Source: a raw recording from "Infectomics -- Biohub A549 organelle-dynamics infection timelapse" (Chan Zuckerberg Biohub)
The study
The archive films live human A549 lung adenocarcinoma cells carrying a fluorescent organelle reporter and a viral-infection sensor, by light-sheet fluorescence and label-free imaging, with and without flavivirus. With this marker, the conditions are uninfected (well A2) and Zika virus at MOI 5 (well B2).

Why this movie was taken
It is one of nine fields of the uninfected control, with no virus or vehicle added; nobody selected it for an event, and it may be uneventful. Top: fluorescence, green = TOMM20 (mitochondria), magenta = mCherry infection sensor. From general knowledge, not the record, such sensors are anchored in the endoplasmic reticulum and move into the nucleus when a viral protease cuts them. Bottom: label-free phase of the same field, one plane. 0.186 µm per pixel; 55 frames, 30 min apart, from 3 to 30 h after the other wells were infected (taking the archive's time as the first frame). Fluorescence is a projection that may not span the whole cell depth, shown with gamma 0.7 and fixed contrast; the brightest parts can saturate. Bleaching, drift and focus are uncorrected. Fields of a well may overlap.

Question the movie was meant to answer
Without virus, how do the mitochondria, the sensor's brightness and location, and the cells' shape and behaviour change, if at all, over these hours?

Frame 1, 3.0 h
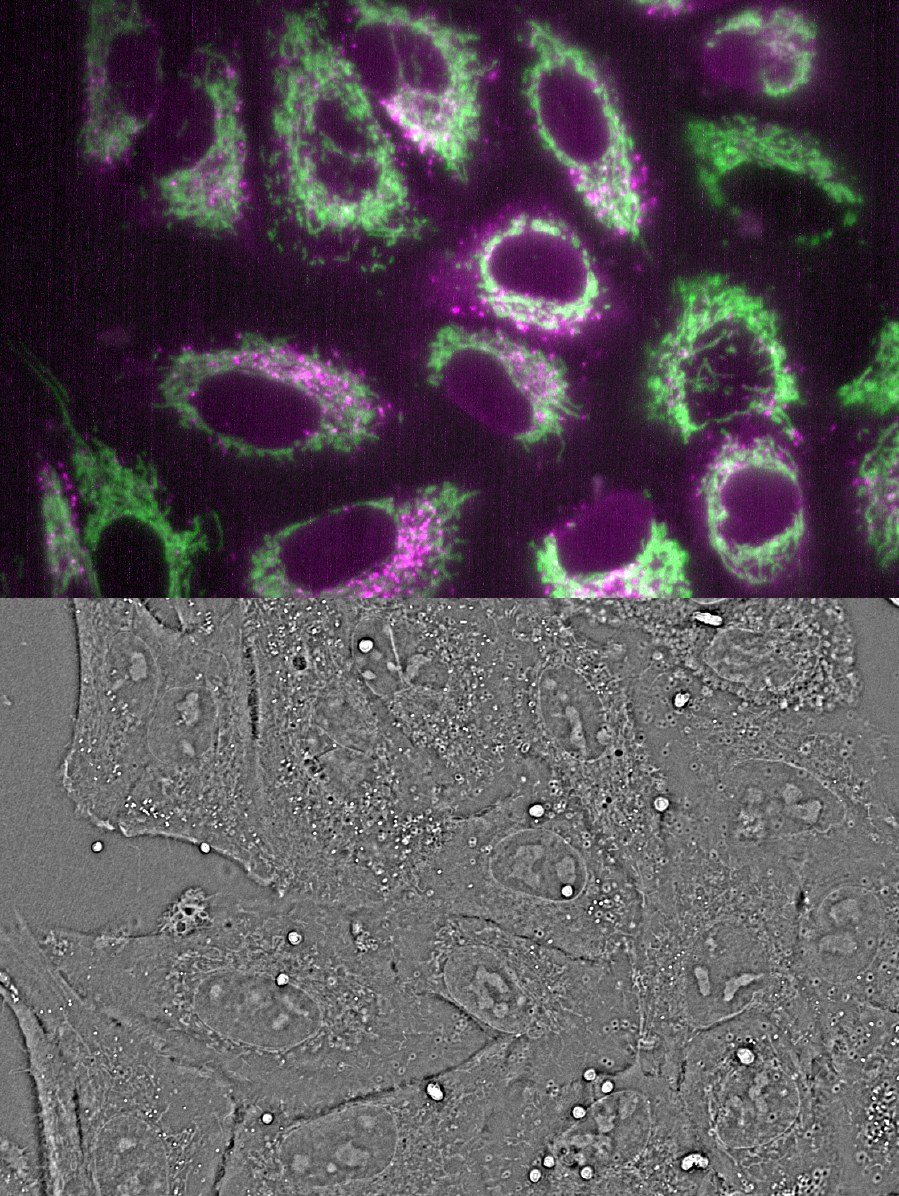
These are human A549 lung adenocarcinoma cells growing as a flat, nearly continuous sheet with an open edge. TOMM20, a receptor of the mitochondrial import machinery, marks the outer membrane, so its signal traces a network that normally keeps fusing, dividing and moving along microtubules. The mCherry sensor is probably tethered to the ER until a flaviviral protease releases it to the nucleus. No virus is present here, so the movie asks how much these readouts change through ordinary growth, division, stress or long imaging.

At 3 h the cells look mostly healthy and in interphase: phase shows smooth nuclear outlines, prominent nucleoli and spread, granular cytoplasm, with no rounded mitotic cell evident. Mitochondria crowd around the nuclei, often more on one side, as threads and short pieces; in one cell, long threads cross above or below the nucleus.

Many nuclei already carry a weak, diffuse mCherry signal, while a few are nearly dark, so expression differs between cells and nuclear signal alone cannot mean infection. It may reflect leaky cleavage or free mCherry. Bright mCherry puncta gather among the perinuclear mitochondria; these are possibly lysosomes, where mCherry resists degradation, though sensor aggregates or autofluorescence are alternatives.

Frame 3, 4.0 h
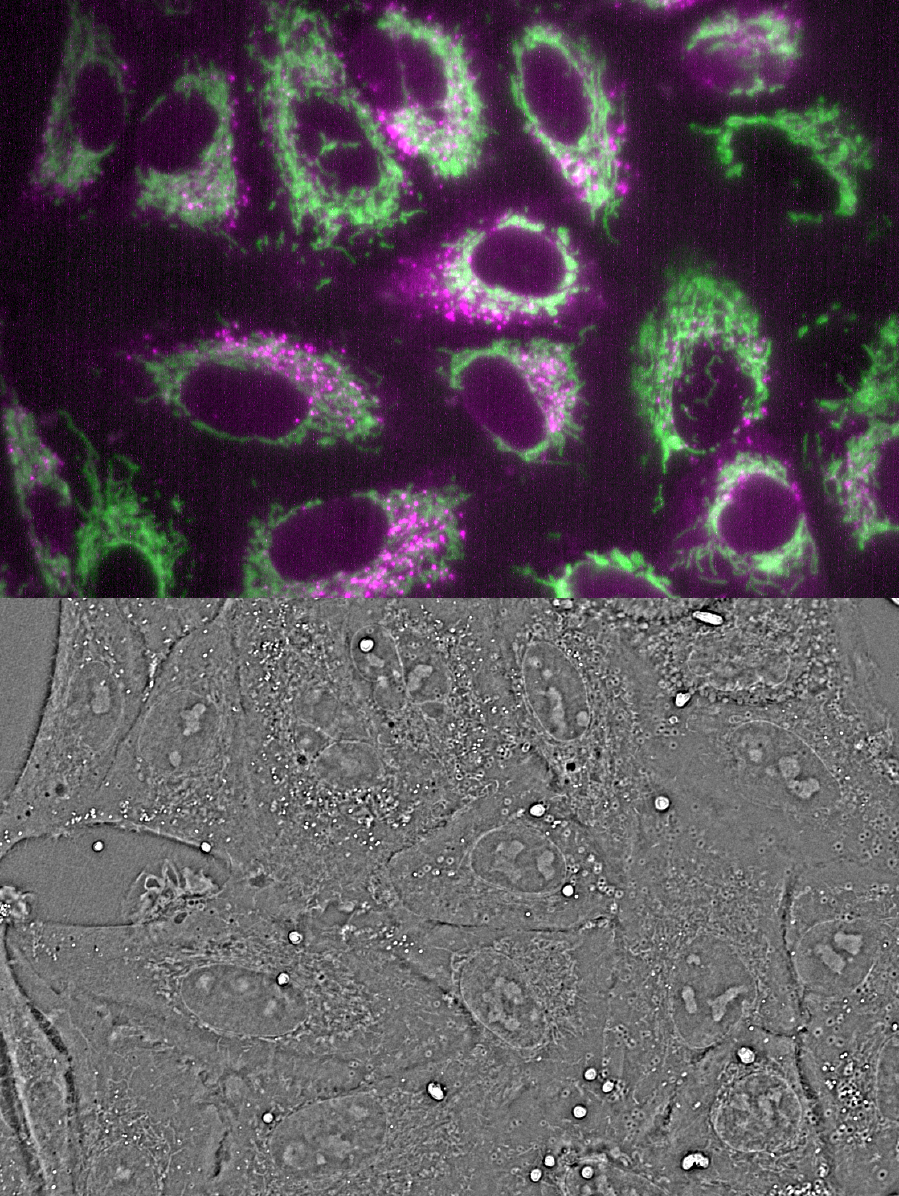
The cells at the open edge are spreading and migrating, as expected of a subconfluent A549 sheet. Phase shows those above the gap pushing their margin outward until, by 4 h, the open bay has become a nearly enclosed pocket. A folded, shape-changing patch on the opposite margin is probably a membrane ruffle, driven by actin. A cell at the bottom has moved largely out of view, and I see no rounded mitotic cell.

Mitochondria are being repositioned within half an hour, probably by microtubule motors as the cells change shape. Right of centre, one network stretches along the cell's long axis, keeping threads over the nucleus; its lower neighbour opens a ring around the nucleus into a fan on one side. Threads persist, with no general fragmentation.

In the central cell, mCherry puncta spread out on one side of the nucleus, which fits mobile vesicles such as lysosomes but does not prove it. Nuclear mCherry shows no clear rise, so there is no sign of new sensor release.

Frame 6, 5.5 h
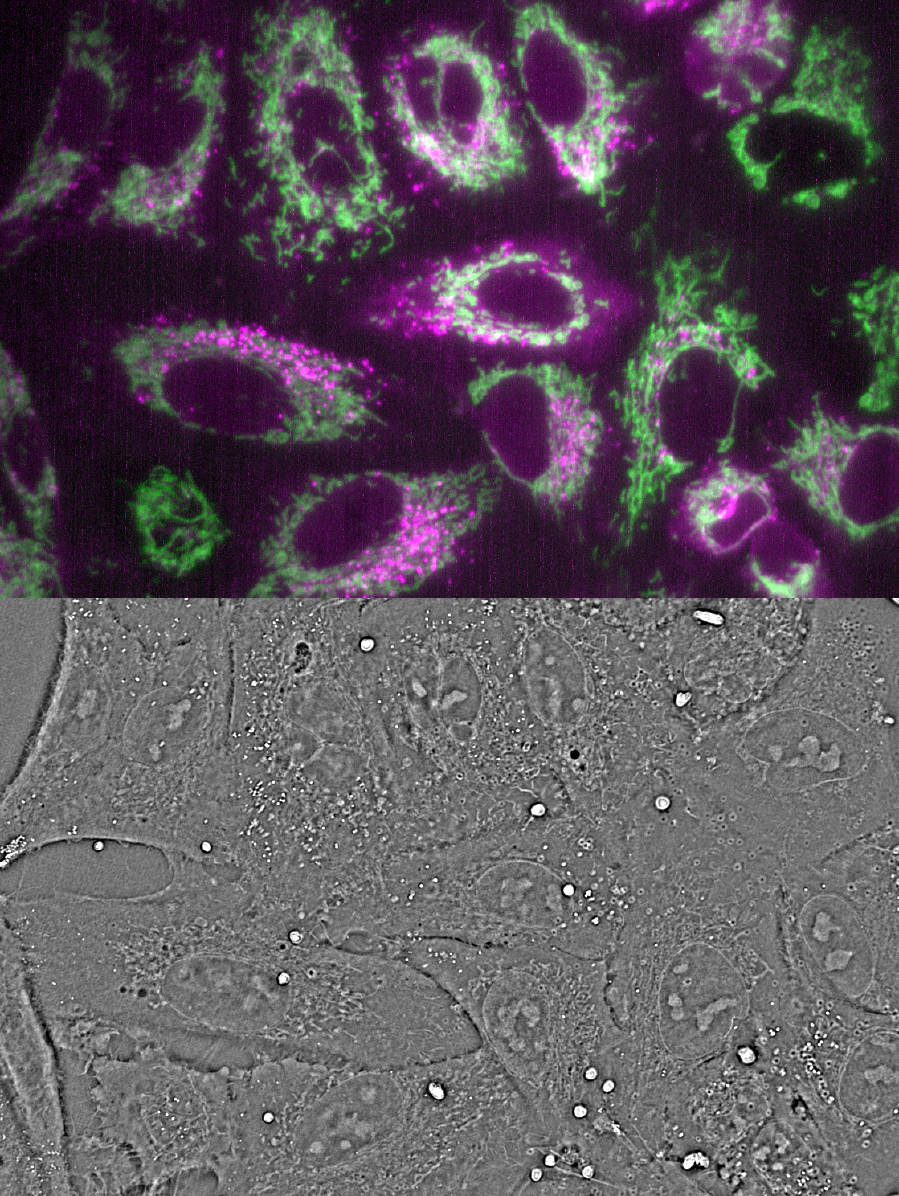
An uninfected cell divides, so this culture is still proliferating under imaging. The lower-right cell, whose mitochondria had opened into a fan, had a coarsely textured nucleus in phase at 4 h, probably chromosomes already condensing. It rounds up by 4.5 h, has become two rounded daughters by 5 h, and both are flattening by 5.5 h. Rounding probably reflects cortical actomyosin tension and loosened adhesion.

Both daughters inherit mitochondria, which already wrap around or cap a reforming nucleus. In the upper daughter, mCherry puncta cluster in a nuclear indentation, as lysosomes gathered near the centrosome might. Diffuse mCherry lies within the daughters' nuclear areas without brightening there; mitosis mixes nuclear and cytoplasmic contents anyway, so this is not evidence of protease cleavage.

Elsewhere, cells keep closing the left-hand pocket, though a new gap opens below it. At lower left, one cell pulls its margin in by 5 h and re-spreads, its mitochondria now a compact tangle. Other networks stay threadlike.

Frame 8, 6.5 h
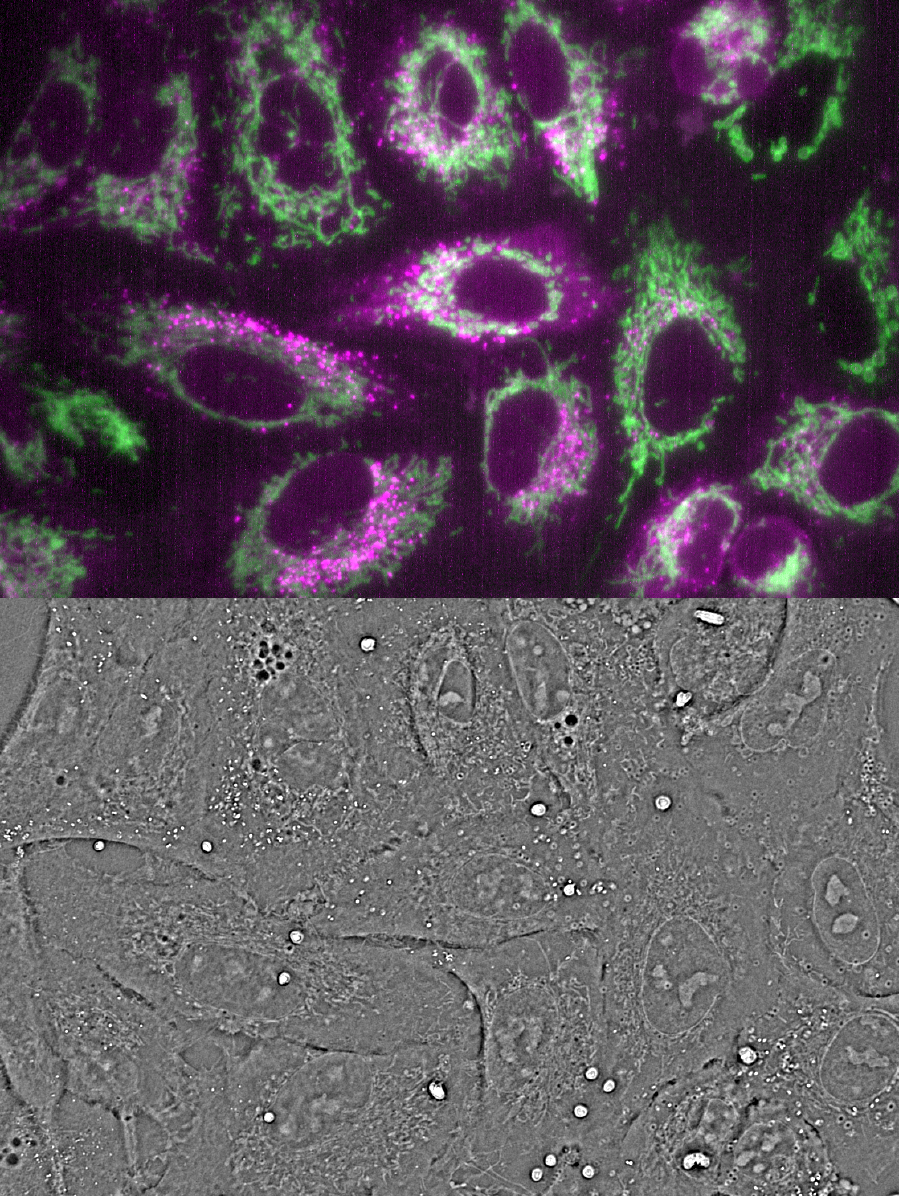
The uninfected sheet is sealing its internal gaps. The elongated cell at left advances its margin across the enclosed pocket, which narrows to about 80 square micrometres by 6 h and to a sliver under its upper margin by 6.5 h, while the newer gap below also fills. This is probably actin-driven lamellipodial spreading. The compact mitochondrial tangle at lower left loosens by 6 h and is elongated by 6.5 h, so that cell's compaction was reversible.

The two daughters keep re-spreading, the upper one faster: its mitochondria extend along its nucleus, while its sister's stay mostly in a cap. Both nuclei look larger, as expected in early G1.

In the upper-left large cell, a few phase-dark vesicles become a cluster of about eight, with a smaller group near a neighbour. Fluid-filled vacuoles, perhaps macropinosomes, are plausible; lipid droplets are an alternative.

Mitochondria keep rearranging without general fragmentation. In the central cell, diffuse mCherry stays brighter in the cytoplasm than over the nucleus, consistent with ER retention. No nucleus clearly brightens.

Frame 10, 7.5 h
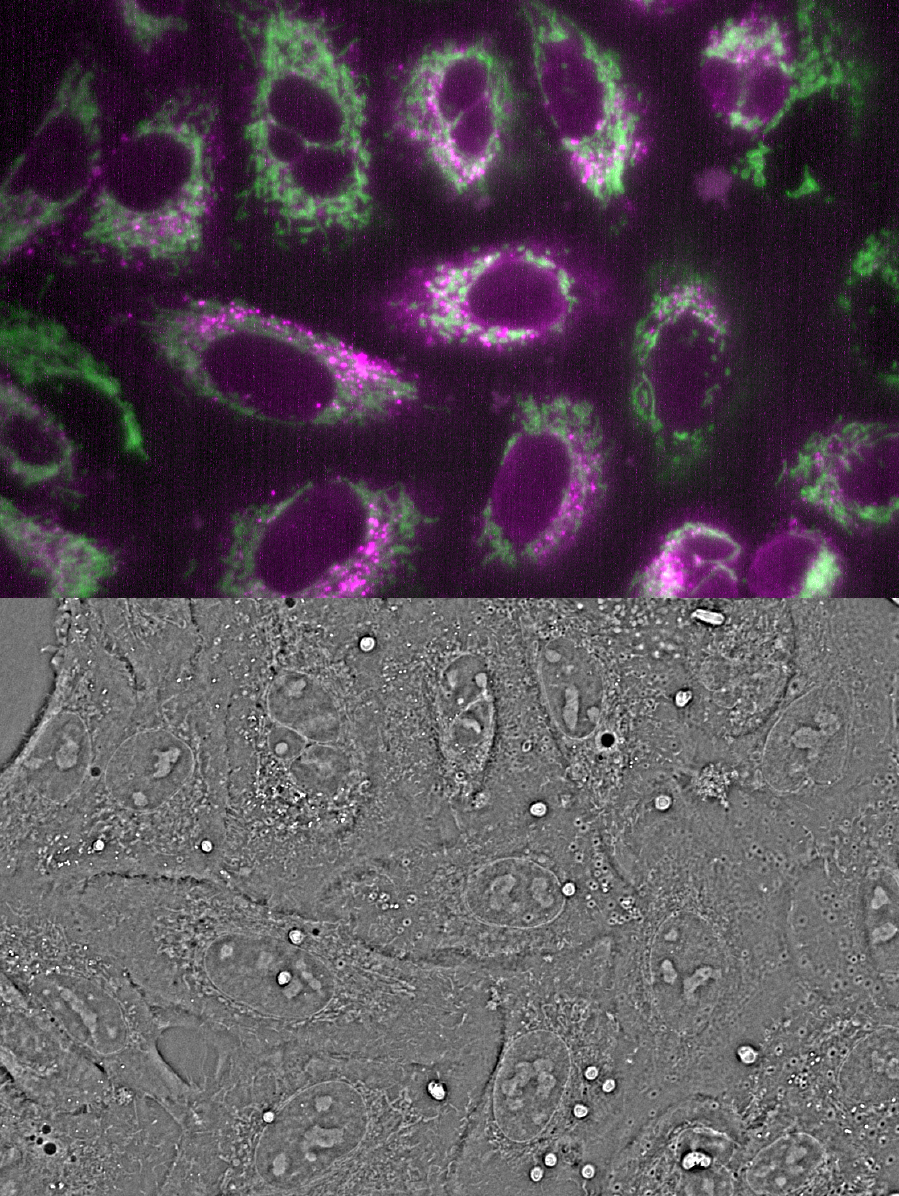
The multi-lobed or multinucleate state of a large upper-left cell is now clear, and it exists without virus. Phase resolves adjoining nuclear compartments with nucleoli, and TOMM20-positive threads run along the clefts between them. Its upper-centre neighbour also has a deeply divided nucleus. Because nuclear outlines sharpen across the field, a focus shift has probably revealed existing lobes; I see no division producing them.

The large cell's vacuole cluster shrinks by 7 h and is gone from view by 7.5 h, whereas its neighbour's small group gives way to one larger vacuole by 7 h. Fusion of fluid-filled endosomes or macropinosomes would explain the latter and weakens the lipid-droplet reading.

The advancing cell seals the last of the enclosed pocket by 7 h. At far left, mitochondria reorganise from a patch into a long curved band as that cell changes shape, and a gap opens nearby. Right of centre, a dense network looks sparse and blurred by 7.5 h; TOMM20 dims by about a quarter across the whole field, so defocus could mimic mitochondrial loss.

The daughters keep spreading. No nucleus shows a clear mCherry rise.

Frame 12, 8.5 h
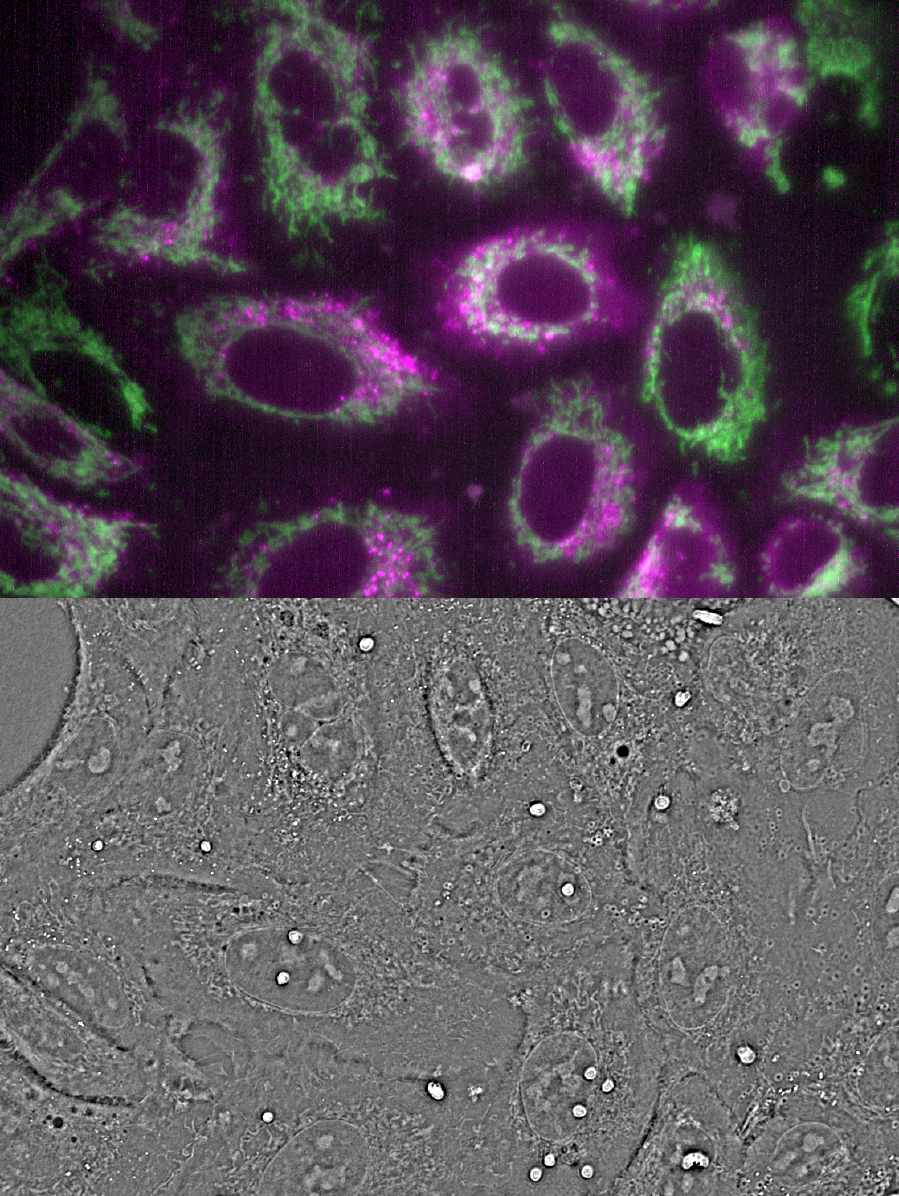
Mitochondria were not lost in the cell right of centre. By 8 h its TOMM20-positive network is again a dense ring with threads reaching both ends, and by 8.5 h it is thicker still. This supports the defocus explanation for its sparse look at 7.5 h. The diffuse mCherry over its nucleus fades as focus sharpens, so some apparent nuclear sensor is probably ER lying above or below the nucleus.

The sheet is also moving. Many nuclei shift a few micrometres away from the opening at upper left, by unequal amounts, while several particles stay put, so stage drift alone is unlikely. The margin there pulls back into a smooth, concave arc, as expected of an edge under actomyosin tension. At lower left, the recent gap persists at 8 h but is largely covered by 8.5 h, probably by an advancing lamella.

In the central cell, mitochondria spread from one side into a more even ring. Its nucleus stays darker than its cytoplasm, and no nucleus clearly gains mCherry.

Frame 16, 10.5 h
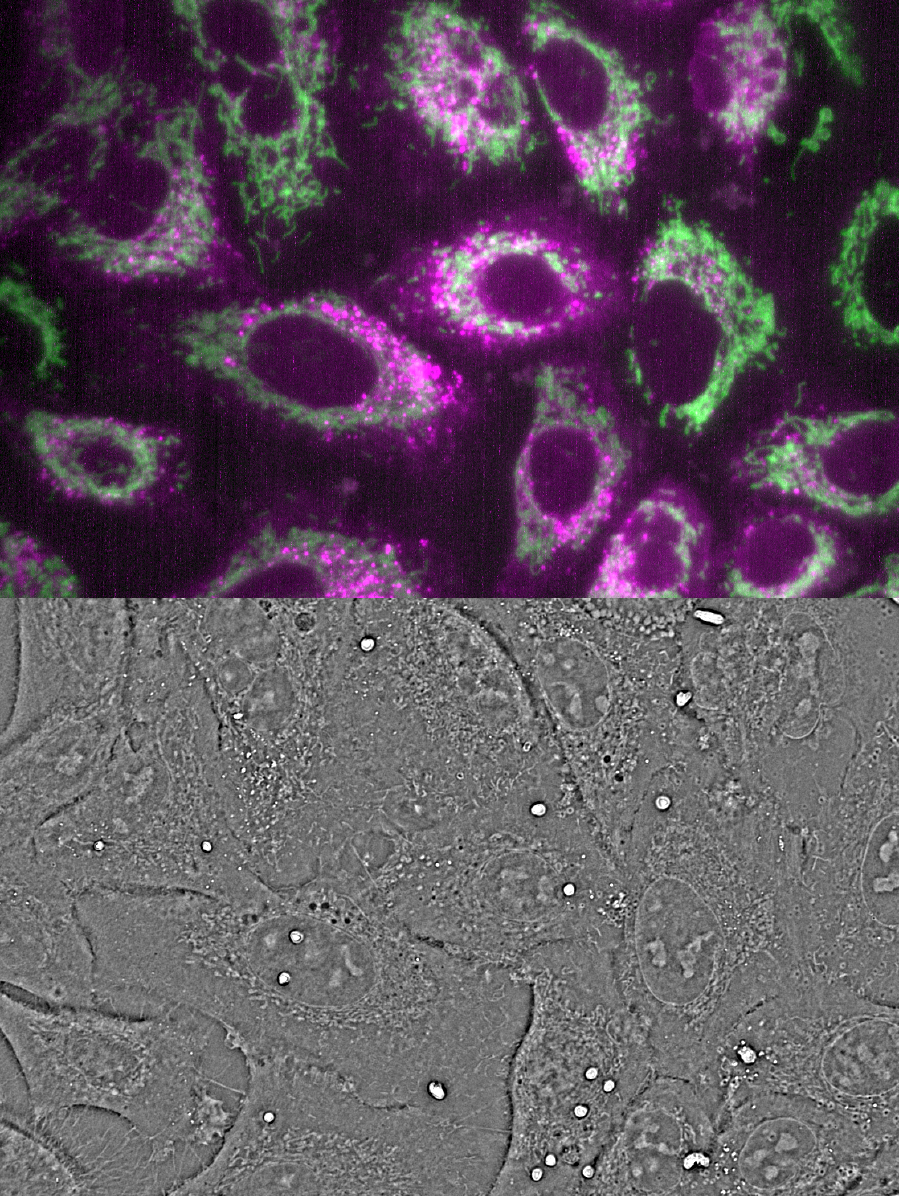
The uninfected sheet remains dynamic, reversing some earlier movements. At upper left, cells advance into the opening until only a sliver remains, carrying the multi-lobed nucleus that way while nearby particles stay put, so the earlier pull-back was temporary. At lower left, one cell compacts its mitochondria into a small ring between concave margins. Fine strands in the gap beside it look like retraction fibres, suggesting contraction faster than adhesion release.

Right of centre, the strongly TOMM20-positive network changes stepwise from a ring to a one-sided crescent, as the nucleus comes to lie off-centre. Its lower-left neighbour gathers mitochondria toward both ends beside a sharpening, nearly straight margin. Motor transport and cell-shape tension probably redistribute these networks; threads persist.

In the cell left of centre, mCherry puncta concentrate at one tip by 10 h, and phase-dark vacuoles appear beside its nucleus. Lysosomal clustering is plausible. Nuclear mCherry shows no clear rise.

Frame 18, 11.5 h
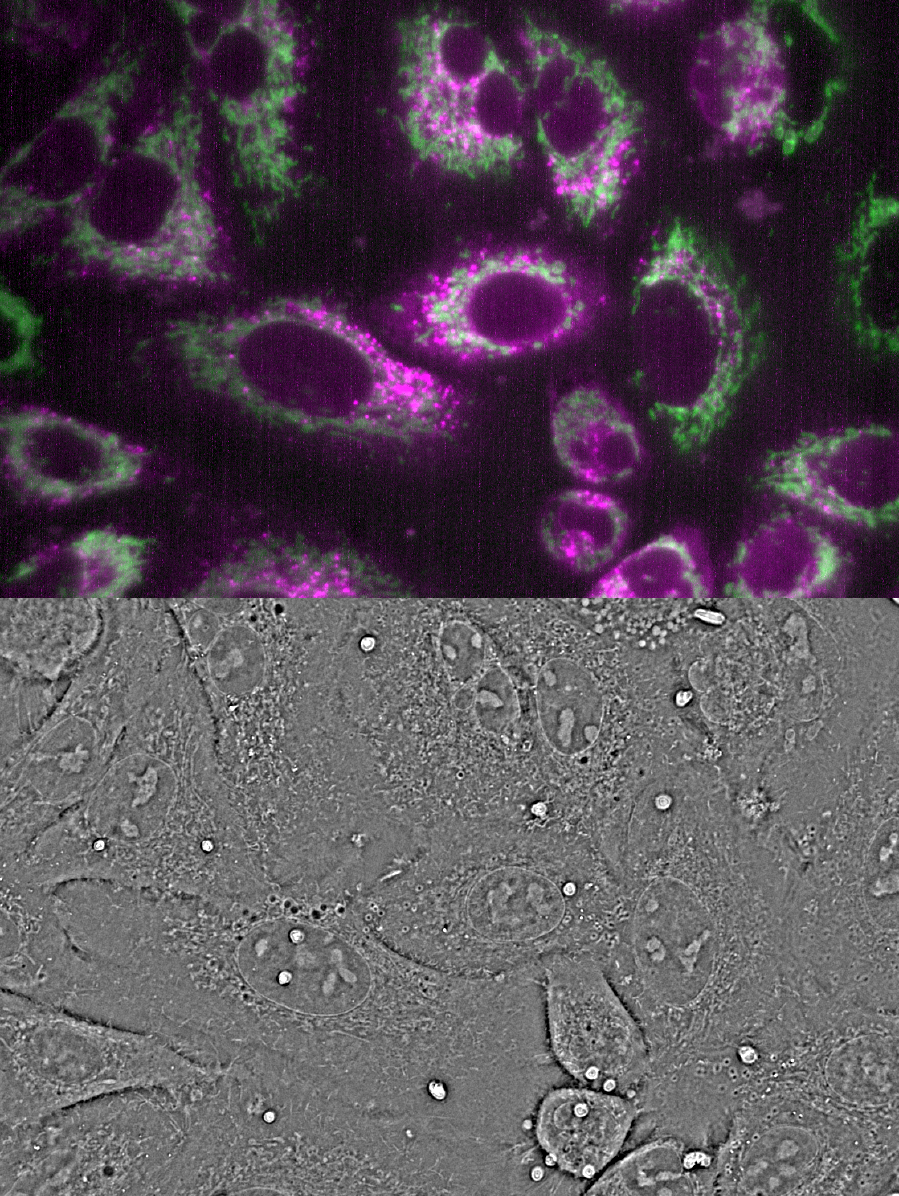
A second cell divides in the uninfected sheet: the lower-left neighbour of the strongly TOMM20-positive cell. The mitochondria and straight margin it showed at 10.5 h were probably partly preparation for mitosis. By 11 h it has rounded up, and mitochondria and mCherry surround a dark bar, probably condensed chromosomes at metaphase excluding both. By 11.5 h two daughters lie apart across that bar, as expected from a spindle perpendicular to the plate. Both inherit mitochondria and mCherry puncta. Diffuse mCherry again overlies their nuclear areas, which fits mixing during open mitosis and needs no viral protease.

At the upper-left edge another cell, dim in TOMM20, draws in its margin by 11 h, leaving strands across the last of the opening, and is strongly rounded by 11.5 h, so it is probably entering mitosis too.

At lower left, spreading cells cover the gap with retraction fibres, and the compact mitochondrial ring elongates with its cell. The upper-centre cell's separate nuclear lobes and many nuclear outlines sharpen. TOMM20 in the crescent network dims, but TOMM20 and mCherry each fall by over a quarter across the field, so a focus change is the likelier cause. No interphase nucleus clearly gains mCherry.

